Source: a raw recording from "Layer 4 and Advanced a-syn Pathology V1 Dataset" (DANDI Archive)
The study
Alpha-synuclein preformed fibrils, which seed Lewy-like aggregates, were injected into mouse primary visual cortex (V1), and neuronal calcium was imaged there in vivo months later, in layer 4 and at an advanced stage of pathology.

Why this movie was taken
It is one of many runs, from the advanced-stage set. Live Thy1-jRGECO1a mouse 1165, V1, 13 months after injection; whether it received fibrils or was a control is not stated. Two-photon imaging of jRGECO1a, a red calcium indicator in excitatory neurons that brightens when they fire; it does not label aggregates. The run is labelled DG, read as drifting gratings; stimulus times are not stored. Left: fluorescence, fixed contrast. Right: same field, dF/F above each pixel's 30th percentile in this clip, black 0% to white +37%; fine speckle is noise, embossed edges are tissue motion. Raw frames 400-999 of 1500 at 10 Hz, 4 averaged per frame (0.4 s), 0 to 59.6 s on the clip clock. Frames were rigidly aligned (shifts up to 5 px) and smoothed in time and space, so brief or faint events are blurred; bleaching is uncorrected. Scale and depth not given; the view may be rotated or mirrored.

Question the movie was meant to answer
Which cells, if any, change their calcium signal during the run, when, and are changes shared or separate?

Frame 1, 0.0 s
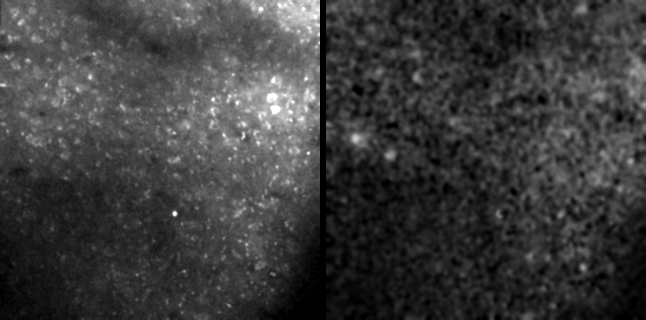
This is the visual cortex of a living mouse, where excitatory neurons receive thalamic and local cortical input and fire when a grating suits their tuning. Spikes open voltage-gated calcium channels; the calcium binds jRGECO1a's calmodulin domain and the indicator brightens, rising quickly and decaying over several hundred milliseconds, so isolated spikes may be lost here. In other work, neighbouring mouse V1 neurons often prefer different orientations, so healthy responses can be sparse and mixed. Fibril-seeded alpha-synuclein could disturb synapses and excitability, but this animal's treatment is unknown and aggregates are unlabelled.

At the start the network looks mostly quiet. Small ring-like profiles fit somata with indicator in the cytoplasm and little in the nucleus, among neurites and many bright puncta. Some puncta may be indicator trapped in lysosomes, a known habit of jRGECO1a, or lipofuscin in this aged brain; steady brightness, even in the two brightest bodies, is not evidence of firing. The dark band is probably a vessel's shadow.

Only two neighbouring, soma-sized spots stand clearly above their own baselines, probably two neurons with raised calcium. A weak, diffuse elevation elsewhere could be neuropil activity, but unbleached indicator or a focus change would look similar. One frame cannot show whether the pair fires together.

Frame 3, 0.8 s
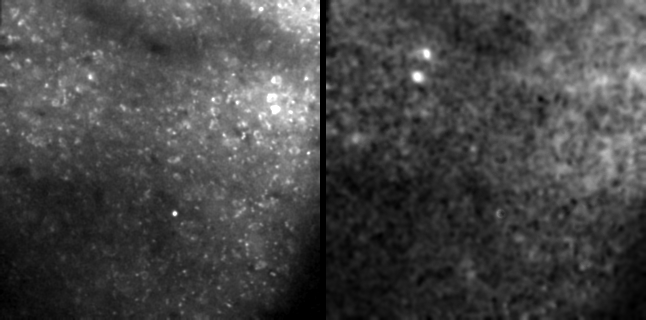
Activity passes from one small set of neurons to another. In the first pair, one soma holds about 60% of its starting signal at 0.4 s and is near baseline by 0.8 s, while its neighbour stays high until 0.4 s and still holds more than half of its signal at 0.8 s. This staggered decay is too fast for bleaching and fits calcium being pumped out after firing stops, with the two cells having separate time courses. Meanwhile two other close neighbours, only faintly raised at first, brighten together and strongly by 0.8 s, probably through short spike bursts. Shared input or similar tuning could align them, as could chance; temporal smoothing hides who led.

The broad elevation on the side with the two brightest bodies strengthens over the same interval. That weakens my bleaching explanation and favours neuropil activity, from many axons and dendrites, though a focus shift remains possible. A ring-shaped soma beside those bodies also stands out more, which could be calcium or focus. No stimulus time links either change to a grating.

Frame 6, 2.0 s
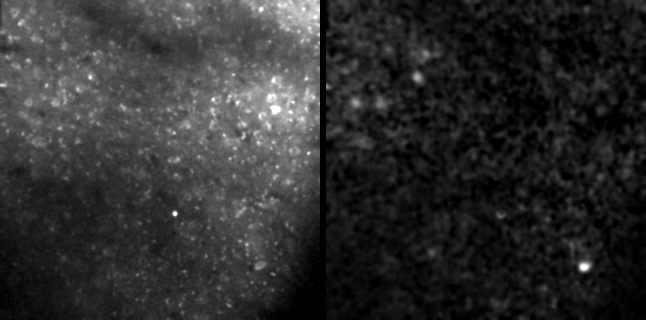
Firing moves on again, to a single neuron far from the earlier pair. That soma rises weakly at 1.2 s and strongly by 1.6 s, stays high at 2.0 s, and its cell body becomes plainly brighter in the raw fluorescence, as expected if a spike burst loaded it with calcium. The pair stays high together through 1.6 s, then separates: one cell loses more than half its signal by 2.0 s while its neighbour keeps more of its own, so any shared drive did not give identical time courses. Two other ring-shaped somata on the pair's side are weakly raised by 2.0 s, possibly modest firing.

The diffuse signal wanes from 1.2 s and collapses across the field by 2.0 s, while the new cell stays active. Fine static structure, such as puncta and soma outlines, keeps the same contrast through the drop, so the tissue did not move appreciably out of focus. Fading neuropil input is therefore the better explanation. The ring-shaped soma beside the brightest bodies dims too, so its earlier rise may be its own calcium or the neuropil around it.

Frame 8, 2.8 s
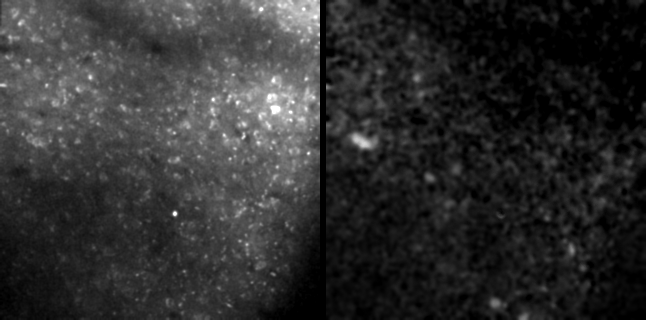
Activity hands over again: the isolated neuron stops firing as a group near the earlier pair switches on. Its soma loses roughly half its signal by 2.4 s and is almost at baseline by 2.8 s, as expected when calcium is extruded and jRGECO1a releases it after a burst. Meanwhile an elongated patch, barely raised at 2.0 s, climbs steadily to become the strongest signal. It overlies crowded ring-shaped somata, so probably two touching neurons are firing, though one cell with a proximal dendrite is possible. Its outer end coincides with the longer-lasting soma of the very first pair, so that neuron is probably active again. The rise over 0.8 s suggests continuing spikes, but smoothing stretches it.

The two weakly raised somata fade, and the last member of the pair decays slowly. Four other small, soma-sized spots, two near the far edge, rise weakly, so several neurons may be joining at low rates.

The diffuse signal drops further around the brightest bodies by 2.4 s, then partly recovers below them. Puncta and soma outlines there keep their contrast, so this uneven change fits local neuropil activity better than tissue tilt or bleaching.

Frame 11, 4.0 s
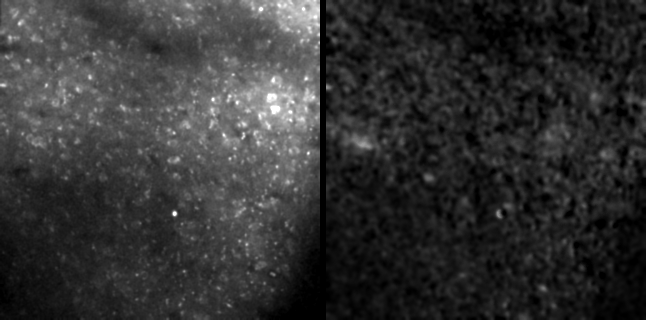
The strongest firing winds down, and its two parts stop at different times. The elongated patch loses its outer end first and shrinks by 3.6 s to one compact, soma-sized spot, still bright; by 4.0 s only a weak smear remains. This favours two adjoining neurons over a soma with its dendrite. The second probably kept spiking longer, then calcium clearance took over once it stopped.

Other cells contribute only brief, modest signals. The two far-edge somata fade by 3.6 s, while a spot between them and the patch peaks at 3.2 s and decays, as a short burst would. One weak spot nearer the patch persists, so low-rate firing is possible there.

As these cells quieten, the diffuse signal returns, most clearly around and below the brightest bodies by 4.0 s. Renewed neuropil input is plausible, but stronger embossing at the isolated punctum points to movement, so the faint rise at one bright body is not secure evidence of firing.

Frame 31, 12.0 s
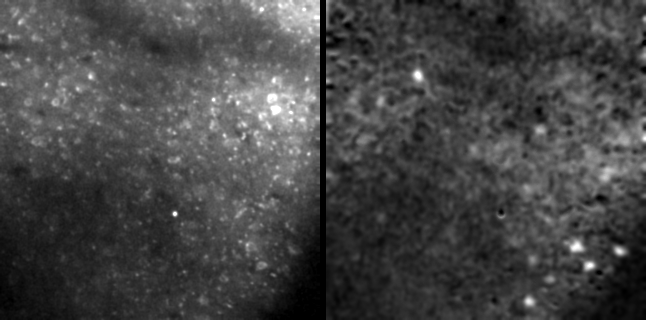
The diffuse signal surges across the whole field at 4.8 s, about four seconds after the surge near 0.8 s, adding roughly 15% to fluorescence; a further rise follows at 9.2 s. A regular return points to neuropil driven by repeated input, possibly the gratings, rather than wandering network state. With the 4.8 s surge the isolated neuron of 2.0 s fires again, outlasts it to about 6.8 s, and two somata on the brightest bodies' side brighten.

That isolated neuron belongs to a local group near the dim field edge. At least five of these cells are up by 9.6 s; two ring-shaped ones are brighter in raw fluorescence at 12.0 s. One stays strongly raised from 10.0 s, suggesting prolonged or repeated spiking, while two others fade near baseline and rise again by 12.0 s.

On the opposite side, one soma at the former patch is active at 8.0 s, probably the longer-lasting of the two, and fades by 10.0 s. A second peaks around 9.6 to 10.0 s; a third, a member of the pair seen at 0.8 s, is raised at 9.2 s and again, strongly, at 12.0 s.

The diffuse signal drops at 10.4 s and returns by 11.2 s, off the four-second step. Strong embossing from 10.4 s means tissue motion contributes, so shared input to the local group is not secure.

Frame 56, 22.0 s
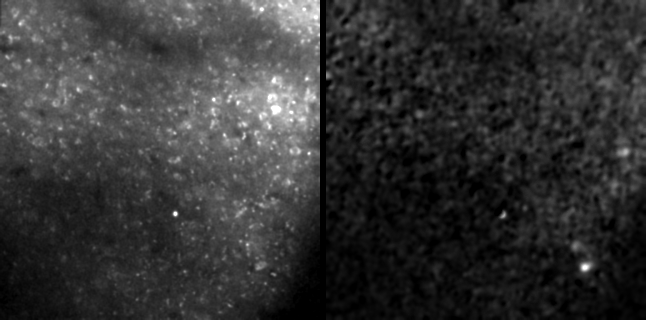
The network gives its largest shared surge, then pulses twice more about four seconds apart, with different somata leading each time. The diffuse signal peaks at 12.8 s, partly amid tissue motion. The pair member already rising at 12.0 s climbs to nearly twice its baseline fluorescence at 13.2 s and stays raised after the surge has collapsed by 14.8 s, so its burst is its own. A second surge at 16.8 s comes with strong firing in two somata beyond and below the brightest bodies, and the local-group neuron first seen at 2.0 s is raised alongside.

At 18.0 s the diffuse signal is near baseline, and only that local-group soma is clearly raised, fading by 19.2 s. A neuron cut by the field edge then leads: its signal appears at 19.2 s and climbs to 20.8 s, probably through repeated spikes, as the third surge peaks. A ring-shaped soma below the brightest bodies peaks around 21.6 s and is decaying by 22.0 s, when the same local-group soma is strongly active again, with a weak neighbour.

A regularly repeating shared input, with each cell firing at its own moment around it, fits this order. Motion could exaggerate the 12.8 s surge, but puncta keep their contrast through the later two.

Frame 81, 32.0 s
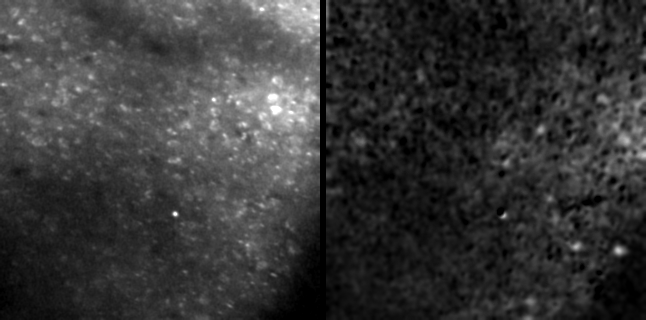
Shared surges return at 24.4 and 28.8 s, still about four seconds apart, and individual neurons fire around and between them. One soma far below the brightest bodies bursts with the first, peaking near 24.8 s. The local-group neuron active at 22.0 s keeps firing through the troughs near 22.8 and 26.8 s, when little else stands out, so it probably has its own drive. The surge at 28.8 s covers most of the field, collapses by 29.6 s and reaches its low at 30.0 s. Puncta keep their contrast through that collapse, so withdrawn neuropil input fits better than a focus shift.

On the side opposite the brightest bodies, a soma at the former touching pair is raised at 28.0 s, falls silent with the network, fires again from 30.4 s, peaks around 31.2 s and fades by 32.0 s. In the local group, the former weak neighbour flickers at 30.4 s and strengthens by 31.6 s alongside another soma nearer the dim edge; the dominant cell of 22.0 s is now quiet. The group therefore changes members.

The diffuse signal regrows from 31.2 s, strongest below the brightest bodies. By 32.0 s blurred raw detail and embossing show brain movement, making weak spots within that rise insecure evidence of firing.

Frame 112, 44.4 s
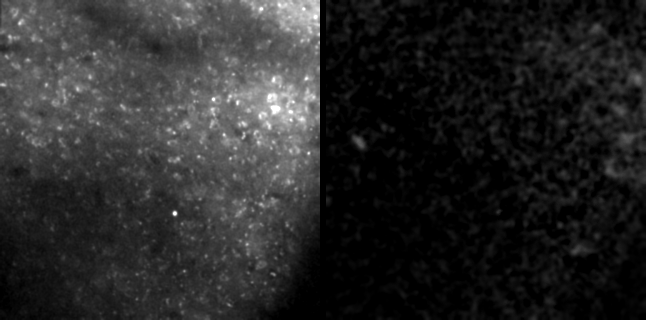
The network keeps pulsing about every four seconds, with surges at 32.8, 36.8 and 40.8 s. The first coincides with a brief brain movement that smears raw detail near 32.4 s, but the pair member of 0.8 s fires strongly with it and is still raised at 34.0 s, after diffuse signal and movement have gone. The surge at 36.8 s is as large as the early ones, with no loss of detail, and local-group somata brighten with it. A smaller rise follows at 39.2 s, strongest on the side opposite the brightest bodies, so the two sides are not always driven together.

At 40.8 s a modest rise, strongest on the brightest bodies' side, comes with several raised somata near that edge. It has largely collapsed by 41.6 s, but an edge soma and another far below it outlast it, suggesting later spiking or slower calcium clearance. Almost no cell stands out from 42.0 to 42.8 s. Two local-group somata are up at 43.2 s and fade by 44.0 s, as brief bursts would. A soma at the former touching pair appears at 44.0 s and strengthens by 44.4 s, as the diffuse signal begins to regrow.

Raw detail is sharper than at 32.0 s because that movement has ended. The lower overall signal therefore fits partial bleaching and weaker input rather than a new focal plane.

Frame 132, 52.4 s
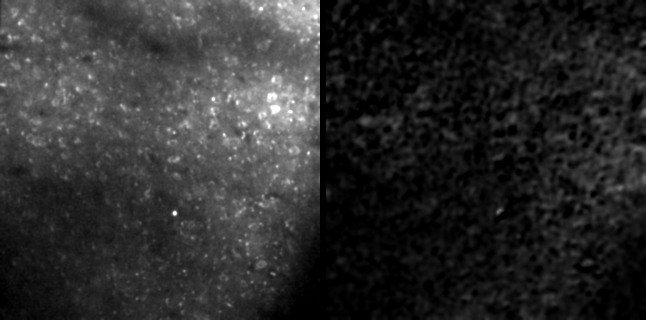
The network pulses at 44.8 and 48.8 s, with somatic firing loosely tied to each. The first surge is confined mostly to the brightest bodies' side, where several somata brighten; one near that edge and the pair member of 0.8 s outlast it at 45.6 s. Brain movement then smears the raw detail from 46.8 to 47.6 s. One soma of the former touching pair is clearly active through it, and a local-group soma near the dim edge rises as detail recovers.

By 48.4 s several scattered neurons are up on both sides of the field, before the second surge peaks. The one near the dim edge is already fading at 48.8 s, while others, including a soma beyond the brightest bodies, strengthen as the diffuse signal spreads. This suggests shared input on top of each cell's own drive.

By 49.6 s the diffuse signal has collapsed, yet one local-group neuron, a large ring-shaped soma, is still raised. It fades through 50.0 s and is gone by 50.4 s, when the field is nearly silent. Its outlasting the collapse fits later spiking or calcium clearance, and is hard to explain by a uniform focus shift.

Diffuse signal regrows by 52.0 to 52.4 s, strongest around and below the brightest bodies, again on the four-second step. One weak spot near the former patch persists from 50.8 s, possibly low-rate firing, though embossing leaves that uncertain.

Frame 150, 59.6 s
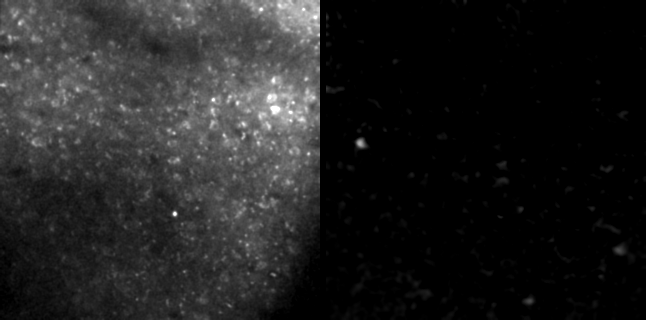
The network gives two more surges, at 52.8 and 56.8 s, then single neurons restart almost alone. The pair member of 0.8 s fires just behind the first, near 53.2 s, and a local-group soma outlasts it. One soma far below the brightest bodies is raised at 55.6 to 56.0 s and faint by 56.8 s, when another at similar depth in the field takes over, peaking around 57.2 s. A neuron cut by the edge near the brightest bodies fires strongly at 56.8 s as diffuse signal rises around it, so local neuropil input probably accompanies its burst. That signal collapses by 57.6 s, while the lower soma is still fading.

At 58.0 to 58.4 s essentially nothing exceeds baseline. Withdrawn input fits, and accumulated bleaching deepens this trough, since the raw field is dimmer; puncta and ring-shaped somata remain sharp, so a large focus change is unlikely. One soma of the former touching pair is nevertheless strongly active at 59.2 s and still raised at 59.6 s, when a local-group soma and the lower soma rise weakly.

The clip therefore supports separate somatic firing around a regular shared pulse. Its four-second step is what repeated gratings would produce, but grating tuning and pathology effects remain untested.

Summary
Excitatory V1 neurons convert synaptic drive into spikes; calcium entering with the spikes brightens jRGECO1a, and clearance dims it. Small, changing sets of somata did this around a shared diffuse pulse that returned every 4.0 s, from about 0.8 to 56.8 s. Each pulse added roughly 7 to 16% to fluorescence, most on the side of the brightest bodies.

The pulse is most likely neuropil calcium driven by a repeated stimulus. It scales with local baseline brightness over an eightfold range, whereas stray screen light would add a fixed amount. Bright puncta and soma outlines change less than the tissue around them, which argues against laser power, and their contrast does not fall with the pulses, which argues against focus. Four other runs, two from this mouse and two from other mice, also have a 4.0 s rhythm, peaking 0.5 to 1.3 s into each cycle counted from recording start, as here. That fits gratings shown on a fixed 4 s schedule. In other work, mouse V1 neuropil responds to gratings more reliably than nearby somata [PMC5519560].

Brain movement, at 9–13.6, 31.6–33.2 and 46.4–47.6 s, distorts the picture but does not stop the rhythm. Baseline falls about 8%, as bleaching could produce. The pulses' fractional size also falls, from about 12% to 8%, though unevenly; simple bleaching would not do that, so weaker input or adaptation is probable.

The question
Largely answered for these cells, not for tuning. Individual neurons clearly change calcium, and both shared and separate changes occur. The diffuse pulse is shared. Somata repeat at their own times around it: one of the pair seen at 0.8 s was raised in nearly every cycle and strongest at 13.2 and 33.2 s; the local-group neuron first seen at 2.0 s fired repeatedly, including 4.8–6.8 and 22–28 s; at least one of the touching neurons opposite the brightest bodies was active at 0.0–0.4, 2.8, 8.0, 13.6, 28.0, 31.2, 44.4, 47.6–48.4 and 59.2 s. A neuron cut by the field edge was strong only near 20.8 and 56.8 s. Smoothing, movement and missing stimulus times prevent a reliable cell count, tuning measurements or exact firing order. Nothing here tests a fibril effect.

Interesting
1. The rhythm is locked to recording start across runs. I am confident of the 4.0 s period and fairly confident that gratings drive it. A smaller rise about 2.4 s after some pulses (39.2 s, strongest opposite the brightest bodies) could be an offset response. Stimulus logs and a shuttered-screen run would decide.

2. Neurons take different places in the cycle. Somata beyond and far below the brightest bodies peak with the pulse, the recurring pair member about 0.4 s later, the local-group neuron about 1.2 s later, and the touching neurons roughly 1.3 s before the next pulse. In the 11 cycles with little movement this is unlikely to be chance. They could respond to grating onset, motion or offset, or be suppressed when neighbours are driven. Confidence is moderate; unsmoothed traces sorted by grating direction over all 1500 frames would test it.

3. One local-group soma at the dim edge fires strongly only around the three movement bouts (9.2–12.4, 31.2–32.0, 47.6–48.8 s). Running enlarges visually evoked calcium transients in V1 excitatory neurons [PMC5030095], so behaviour could recruit it; movement could also carry it into focus. Confidence is low. Wheel and pupil records plus a calcium-independent fluorophore would decide.

